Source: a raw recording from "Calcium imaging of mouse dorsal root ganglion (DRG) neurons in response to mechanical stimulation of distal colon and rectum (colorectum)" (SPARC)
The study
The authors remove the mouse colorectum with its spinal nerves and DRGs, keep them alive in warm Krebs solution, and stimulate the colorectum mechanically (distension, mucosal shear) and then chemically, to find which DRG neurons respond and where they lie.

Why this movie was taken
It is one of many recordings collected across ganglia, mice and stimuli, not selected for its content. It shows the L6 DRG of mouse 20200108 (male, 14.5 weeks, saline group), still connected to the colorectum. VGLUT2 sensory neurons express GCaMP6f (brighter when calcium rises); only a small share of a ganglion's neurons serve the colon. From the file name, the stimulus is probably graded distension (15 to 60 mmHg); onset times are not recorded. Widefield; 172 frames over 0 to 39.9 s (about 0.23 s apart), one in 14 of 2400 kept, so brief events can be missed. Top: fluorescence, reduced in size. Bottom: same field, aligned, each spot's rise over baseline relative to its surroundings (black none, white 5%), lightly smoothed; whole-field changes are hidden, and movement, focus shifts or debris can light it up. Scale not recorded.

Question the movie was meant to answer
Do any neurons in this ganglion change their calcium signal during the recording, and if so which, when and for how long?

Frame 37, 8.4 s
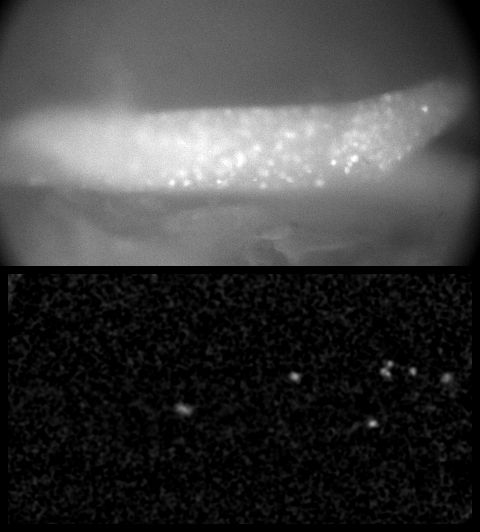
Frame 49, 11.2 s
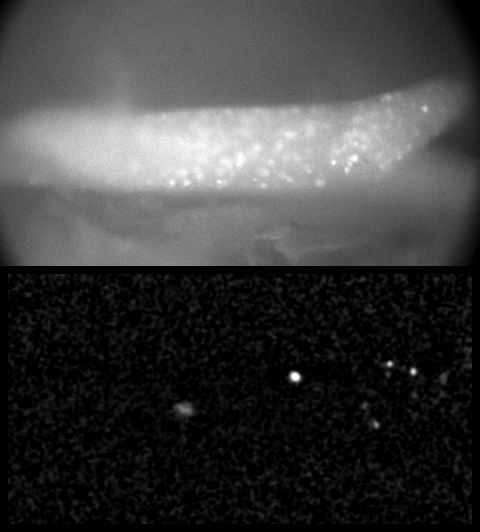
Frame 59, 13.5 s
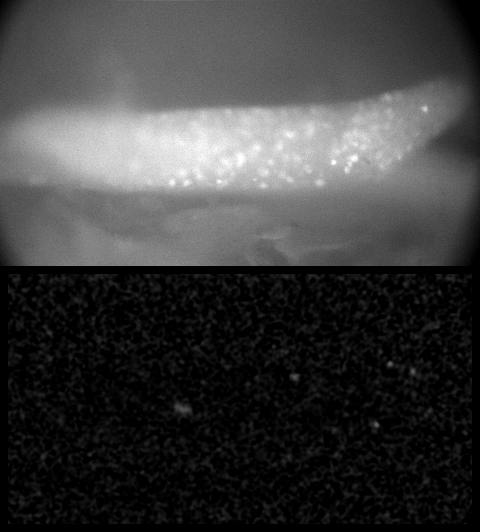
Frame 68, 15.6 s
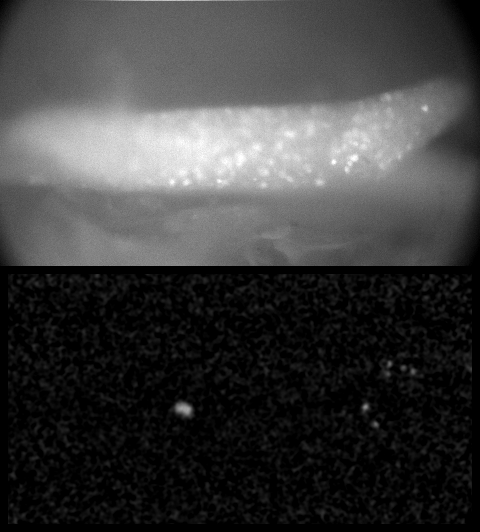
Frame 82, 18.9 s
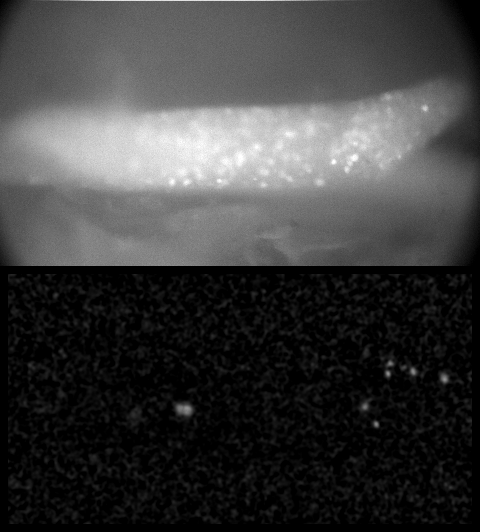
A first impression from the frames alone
One afferent has a non-monotonic relation to the stimulus: absent, saturating, weak and late, moderate and adapting, then strong with no step. Seen: the neuron is silent in wave 1 and at the map ceiling for seconds in wave 2. In wave 3 it reaches only just over 2%, from 16.3 to 17.5 s. In wave 4 it is moderate and gone by 24.7 s, and it is near the ceiling again from 29.2 s with no tissue shift. Established: a simple stretch afferent should respond more, or at least as much, as pressure rises. Inference: its ending may sense something only loosely tied to pressure, such as local folding, shear, contents moving past it or wall relaxation. It may instead have a history-dependent state, with recovery after its strong second-wave discharge.

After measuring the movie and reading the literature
A gut nerve cell tracks pressure only loosely
One sensory neuron supplying the mouse colon was silent at the first pressure step, strong at the second, weak and late at the third, moderate at the fourth, and strong again two seconds after the last step seemed to end; the weaker third response repeated in the only other usable run, but there the fourth step was the strongest.

What cannot be tested comes first: no pressure record, valve times or colon video exist, and step order was never varied. The pattern below is seen; its cause is not.

The colorectum was probably inflated in four rising 5 s steps. The ganglion shifts at about 1.4, 8, 14.6 and 21 s and returns about 5 s later, most at the fourth. One neuron, N, is silent at the first step and rises 13% over its surroundings at the second. It reaches 4.9%, late, at the third and 7.8% at the fourth, adapting before that step ends. From 28 s it rises to 9.5%, two seconds after the last step and without movement. The fall from step 2 to 3 is five times the largest change at comparable sites; the recovery at step 4 is only modestly above them. The sequence is present in raw fluorescence for every soma and ring choice tried, so the map did not create it.

The whole sequence occurs in one of two usable runs. In the second, step 1 silence and a smaller step 3 repeat, but step 4 is strongest. There the map suggested little late activity, yet the raw soma stays about 5-6% up after the last step; this is sustained rather than a bout, and drift is not excluded. N's pressure relation is therefore loose and variable, not a fixed non-monotonic code.

Four of eight measured cells in this movie dip at step 3 and three rise, so a simply weak third step is not enough. A second site that I first counted as dipping in three runs passes its null in two, and that claim is withdrawn.

My preferred reading (about 40%) is that the ending follows local wall state as well as pressure. Colorectal muscular afferents respond to contraction. The group's earlier bath contained nifedipine; the 2021 text does not mention it. No contraction was seen here. Late bouts in two shear movies fit, but one may be an off-response. History-dependent responsiveness is close behind (about 30%): in both runs the largest increase over the preceding gap is at step 2 (noticed afterwards). After-discharge may explain late firing.

The source paper sorts cells by threshold and the text read does not discuss this pattern; Figure 6B may show similar traces. The nearest opened paper, on hysteresis in cat bladder afferents, already shows that firing is not fixed by pressure alone. What remains is one mouse colorectal example. Randomised, recorded pressures with colon video, with and without nifedipine, would decide.

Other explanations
1. History-dependent responsiveness after the strong step 2 discharge, with only about 1.5 s of rest (about 30%). For: in 2 of 2 runs the increase over the preceding gap is largest at step 2 (main about 8.5, then none, then 4.4; lyr1_2 about 9.4, 4.7, 5.9; derived from a check, post hoc). Against: does not by itself explain the late bout, nor why the step 3 mean falls 77% in one run and 19% in the other.

2. Step 3 delivered weakly or steps out of order (about 15%). For: 4 of 8 measured cells in main (N, A, C, D) dip at step 3. Against: 3 of 8 (B, F, H) rise there; in lyr1_2 4 of 10 rise and in lyr3_1 3 of 4. The fourth shift is largest in 3 of 3 runs.

3. After-discharge following the strongest step, or spontaneous/ectopic firing, added to step responses (about 13%). For: D and F are also active after step 4 in main and x388 y98 bursts at 25-30 s in lyr1_2; N stays raised after step 4 in lyr1_2. Against: N was at baseline for about 3 s before its late bout in main; it does not explain step 3.

4. Movement, focus or edge artefact (about 2%). Largest excursions occur without movement and exceed the nulls.

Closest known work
Nearest: PMC4983075 (opened, passages). Cat bladder afferents in sacral DRG show hysteresis (Hmax about 0.86), and it cites fibres that decrease or plateau at high pressure. Same: a distension afferent's firing is not a single-valued function of pressure. Differs: bladder, cat, in vivo electrodes, measured pressure. What is left as new is only a mouse colorectal GCaMP example.

PMC5550413 (opened, passages): rat bladder afferents enhanced during microcontractions; contractions were measured there, not here.
PMC6288476 (opened, passages): colorectal muscular afferents respond to distension and contraction.
PMC6513768 (opened, passages): same group and stimulus, with nifedipine; classes by threshold, no such type in the passages read.
PMC3791392 (opened, passages): stretch drives mouse rectal endings with contraction blocked, so contraction is not required.
PMC13254814 (not opened, search abstract): bladder afferent classes under graded pressure.

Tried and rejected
Could processing produce it? The map clips at 5%, subtracts surroundings and sets its own baseline. It made the late bout look closer to step 2, and in lyr1_2 it hid a late raw elevation (map mean 0.53% against about 5.6% raw, soma-shaped; slow drift not excluded). It did not create the main sequence, which is in the raw top panel for all 12 ROI choices. Keeping one frame in 14 can miss brief events but not multi-second ones. Widefield light from another cell above or below is not excluded.

Measurements against my first reading: the late signal in lyr1_2 is not weak in raw data; the x389 y97 dip in lyr1_2 (0.93) is inside the quiet-site null (maximum 1.27), and its recovery in lyr3_1 (1.61) is at the null maximum (1.63). So 'dips in all three movies' is withdrawn. The N dip in lyr1_2 (1.9; 2.0-2.9 across ROIs) is only modestly above its nulls (1.32 and 1.27).

Also rejected: a fifth stimulus at 27.5 s (no shift; A, B, C, E silent, a check, though F and D are active); a uniformly weak step 3; different cells at the same position (centroids agree within about 1.5 px in three movies). A shear response and pre-flow firing are not established.

